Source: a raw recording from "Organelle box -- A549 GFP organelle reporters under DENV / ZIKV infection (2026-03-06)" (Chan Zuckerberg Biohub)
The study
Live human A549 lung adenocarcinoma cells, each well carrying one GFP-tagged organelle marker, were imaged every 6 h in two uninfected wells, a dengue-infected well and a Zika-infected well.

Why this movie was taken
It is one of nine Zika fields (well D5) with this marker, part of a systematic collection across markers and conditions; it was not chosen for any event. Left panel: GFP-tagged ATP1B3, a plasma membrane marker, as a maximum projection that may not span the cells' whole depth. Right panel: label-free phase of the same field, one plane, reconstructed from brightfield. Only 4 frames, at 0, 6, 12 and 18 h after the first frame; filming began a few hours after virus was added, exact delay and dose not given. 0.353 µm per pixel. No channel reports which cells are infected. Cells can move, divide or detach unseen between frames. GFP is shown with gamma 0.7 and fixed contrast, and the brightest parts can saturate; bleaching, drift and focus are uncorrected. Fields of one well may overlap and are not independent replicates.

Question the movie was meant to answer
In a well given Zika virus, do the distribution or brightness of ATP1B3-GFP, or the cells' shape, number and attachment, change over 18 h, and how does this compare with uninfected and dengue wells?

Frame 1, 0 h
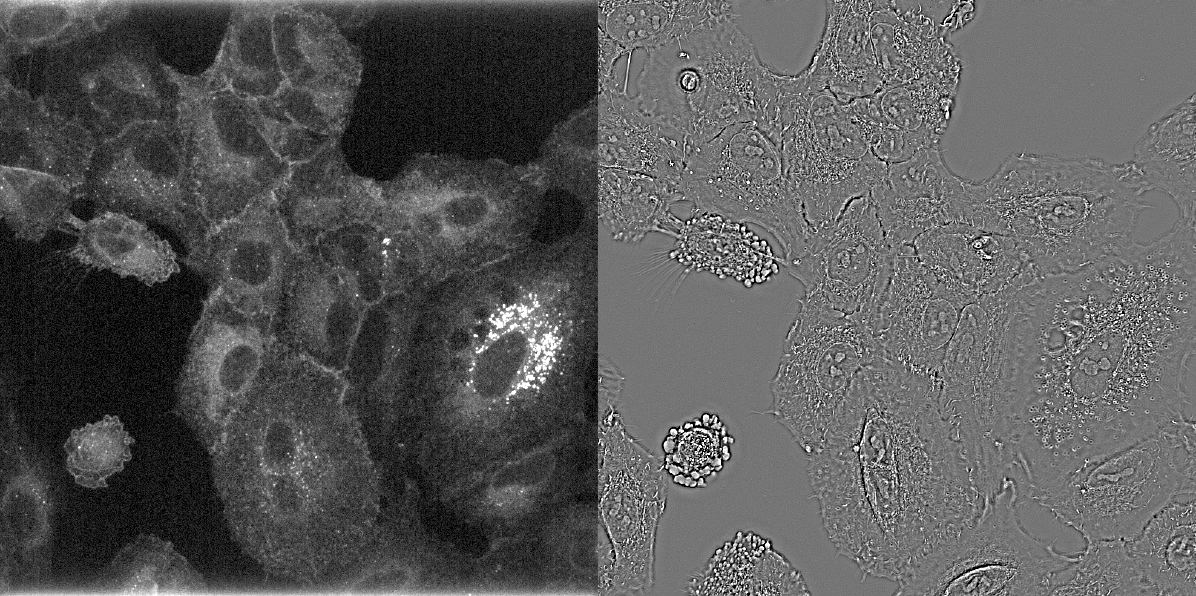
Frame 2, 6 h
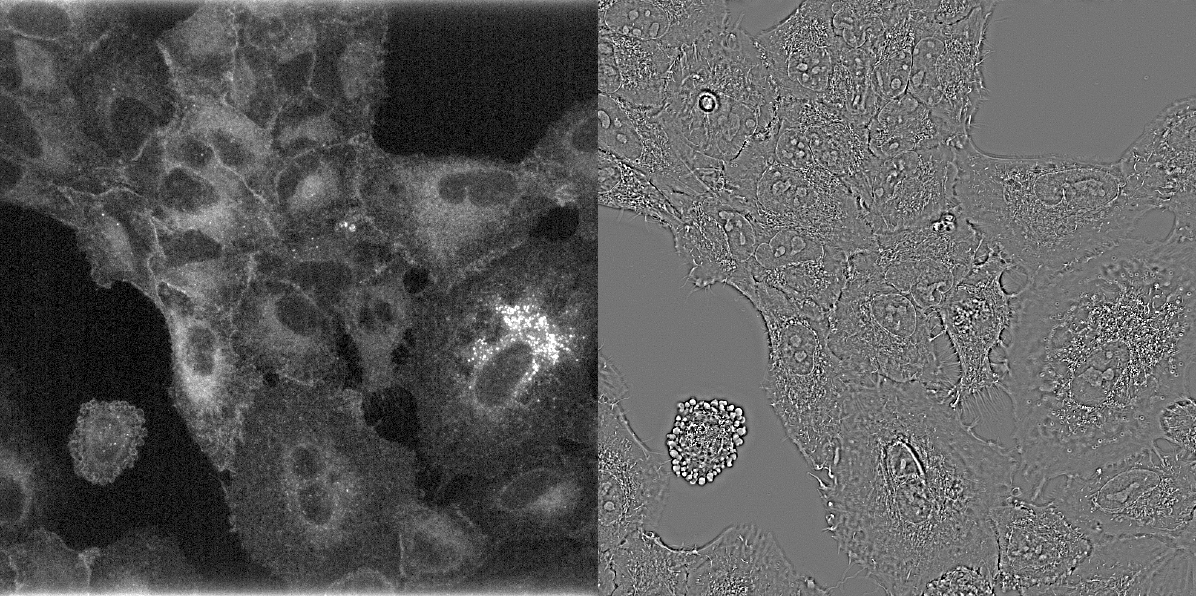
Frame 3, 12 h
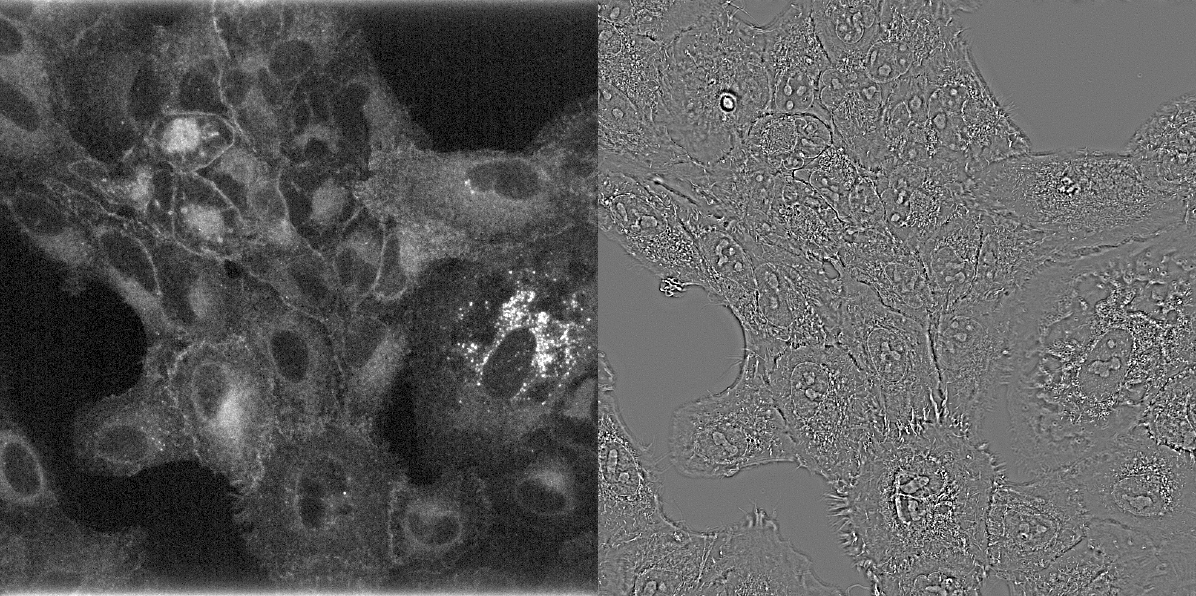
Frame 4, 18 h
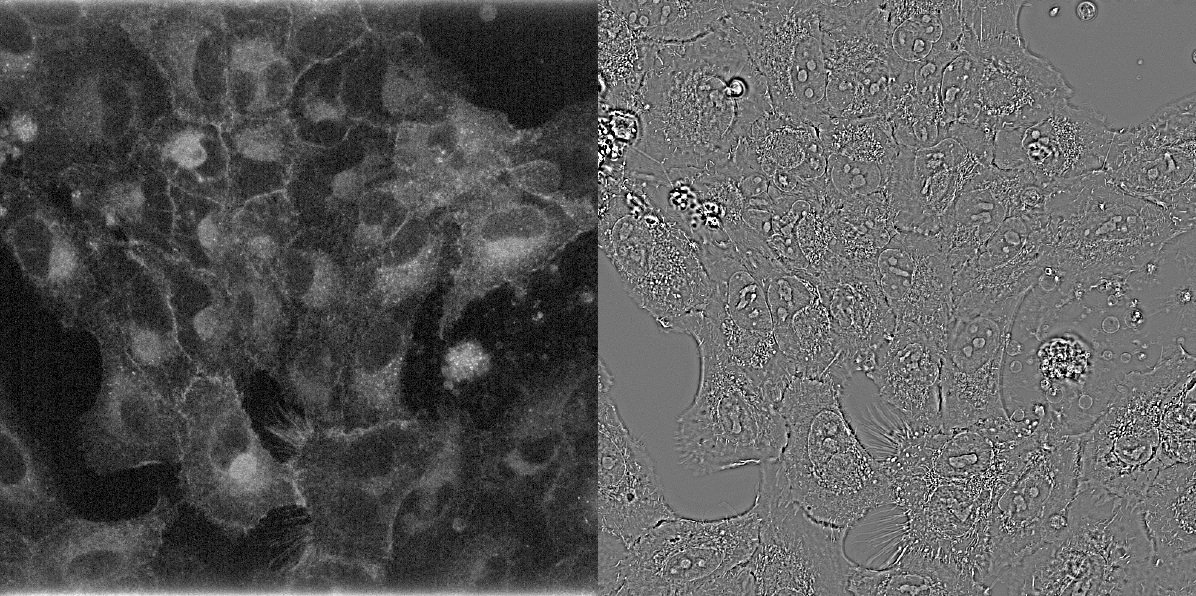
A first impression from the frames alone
Internal ATP1B3 gathers into one compact, rounded mass beside an indented-looking nucleus while the rest of the cell dims. Frames show single rounded ATP1B3 masses against the nucleus, rare at 6 h, clear in several central cells at 12 h and in more cells at 18 h, with contacts still outlined. The earlier field comparison found such masses growing commoner in both Zika fields and rarer in uninfected fields. From other work, Zika and dengue gather ER membrane beside the nucleus, and a pump subunit assembled in ER would be carried along. Inference: the mass may be pump held in reorganised ER, so a plasma-membrane marker would be reporting ER remodelling. Golgi retention, a recycling compartment or a thick cell centre would look similar, and infection is unmarked.

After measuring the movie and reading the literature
Sodium-pump label stands out beside nucleus, Zika well
In three of three fields from one Zika-treated well, a tagged part of the cell-surface sodium pump increasingly stood out as a compact body beside the nucleus (40 bodies at 18 h, against 9 in two uninfected fields and 6 in one dengue field); whether infection causes it, and which compartment it is, were not tested.

What is missing comes first: no infection marker, no ER or Golgi marker, no z-stack and one Zika well. The bodies described here are seen; their cause and identity are not tested.

ATP1B3 is the beta-3 subunit of the sodium pump. It is made in the endoplasmic reticulum (ER) and should end up at the cell surface. In this Zika field the tag outlines contacts throughout, but from 12 h several cells also carry a compact, rounded body against the nucleus, with more at 18 h and a mild case at 6 h.

Ordinary cells have diffuse juxtanuclear signal in every condition, so the question is whether bodies with edges become commoner. A detector requiring dimmer surroundings in nearly all directions gave, over 0/6/12/18 h, 5/5/10/19 here and rises in both other Zika fields, but 7/5/5/5 and 3/4/2/5 in the uninfected fields. Dengue rose briefly (7/6/10/6), equalling two Zika fields at 12 h. After removing false hits, 18 h held 40 bodies in three Zika fields, 6 in one dengue and 9 in two uninfected: per rough nucleus count 0.24-0.38, 0.12 and 0.08-0.10. A stricter score for compactness left 12, 1 and 4. Uninfected fields reached similar cover, so crowding alone does not explain it.

"Gathers" is not shown. The bodies are no brighter than uninfected juxtanuclear signal; the surroundings dim. Median cell signal falls 16-22% from 6 to 18 h in Zika fields and 17% in dengue, while it rises in uninfected fields. Dengue therefore dims with few late bodies. Maximum projection could alter absolute brightness, but shared contrast and projection do not explain a difference in sharp-edged bodies between wells.

In phase, 10 of 40 Zika masses and 0 of 15 others were picked from shuffled crops as round, fine-textured domains rimmed by granules. An automatic texture ratio did not detect this, so it is one reader's visual result.

The best explanation, about 60%, is ER-held pump carried into the Zika replication compartment. The nearest paper opened shows Zika concentrating ER into such perinuclear compartments from about 16 h; others show a toroidal form and one-sided clustering in A549. ER retention of the pump's beta subunit is known under high carbon dioxide. Golgi retention, an aggresome, thickness and a whole-well effect remain open.

The record reports no result. The compartment is well known; what I did not find in print is a sodium-pump subunit marking it, or its label-free outline. A decisive test is NS3 or dsRNA staining with calnexin and GM130, plus Endo H and surface labelling of ATP1B3, in replicate wells.

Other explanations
Golgi or recycling-compartment retention, about 17%. For: juxtanuclear, and diffuse juxtanuclear signal occurs in every condition. Against: published work finds Golgi dispersed at the surface or core of the Zika compartment, not a solid ball. Not excluded without markers.
Aggresome-like body at the centrosome, about 10%. For: Zika replication vesicles in A549 take on aggresome features, and mitochondria condense around vesicles in West Nile infection. It overlaps the main explanation, as the same paper places modified ER there.
Thickness, crowding, rounding or dying cells, about 10%. For: masses are clearest in crowded areas, some Zika cells are dying, and a maximum projection can brighten thick cell centres. Against: uninfected fields reach similar cell cover (0.93, 0.84) and nucleus proxy (51-53) without the rise; some masses have a bounded domain in the single phase plane of attached cells.
Imaging artefact, about 3%. Fixed contrast and gamma were shared and gamma was undone; there was no averaging over time. Bleaching or focus could dim one well, but would not give sharp-edged bodies; max projection can alter absolute brightness.
A well difference unrelated to virus cuts across all of these and is not excluded.

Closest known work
Nearest, PMC10754076 (opened, passages): live super-resolution imaging shows Zika concentrating host ER into perinuclear main replication compartments, rising from 16 h and in >80% of infected cells by 32 h; dengue does likewise. Same: single perinuclear mass, similar timing. Differs: ER reporter, time-lapse in HeLa; passages read did not deal with a plasma-membrane protein. Left as new: a sodium-pump subunit marking a similar body, and its label-free outline.
PMC13288479 (opened, passages): Zika and West Nile replication vesicles cluster on one side of the nucleus in A549, with modified ER and a vimentin cage. Same cell line; antibody staining, no pump in passages read.
PMC13517270 (opened, passages): toroidal juxtanuclear Zika compartment recruiting ER and Golgi. No pump in passages read.
PMC8699624 (abstract only): toroidal Zika viroplasm organised by microtubules.
PMC9640912 (opened, passages): perinuclear ER signal rises over 20 h in dengue, not in uninfected cells. ER reporter.
PMC7073107 (opened, passages): hypercapnia retains the pump's beta subunit in ER, with less at the surface, in alveolar epithelial cells including A549. No virus.
PMC7363852 (opened, passages): pump inhibitors block Zika; pump location in infected cells not found in passages read.
PMC10698153 (opened by word search): proteome of Zika-remodelled ER; 'ATP1', 'ATPase' and 'plasma membrane' gave no match; supplementary tables not available.

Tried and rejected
Phase texture ratio, ring over core, at all hits: did not separate conditions (0.91-1.08 Zika, 0.96-0.99 others at 18 h), so the phase claim rests on visual scoring of shuffled crops; two doubtful crops were left out before labels were revealed, and their conditions were not looked up. All ten picks falling in Zika is modest evidence (40 of 55 crops were Zika; about 3% by chance by hand calculation, if masses were independent, which they are not).
Absolute brightening of the mass: not supported by medians.
Strictly compact masses: 12 in three Zika fields, 1 dengue, 4 in two uninfected at 18 h, a small excess; the uninfected ones have low contrast (1.51-1.66).
Proteomics of cell-surface pump and dengue-pump trafficking: nothing on point.
Nucleus proxy is rough and undercounts some frames, mainly at 0 h. Scoring was by one reader who had already seen the movies, so blinding is weak.

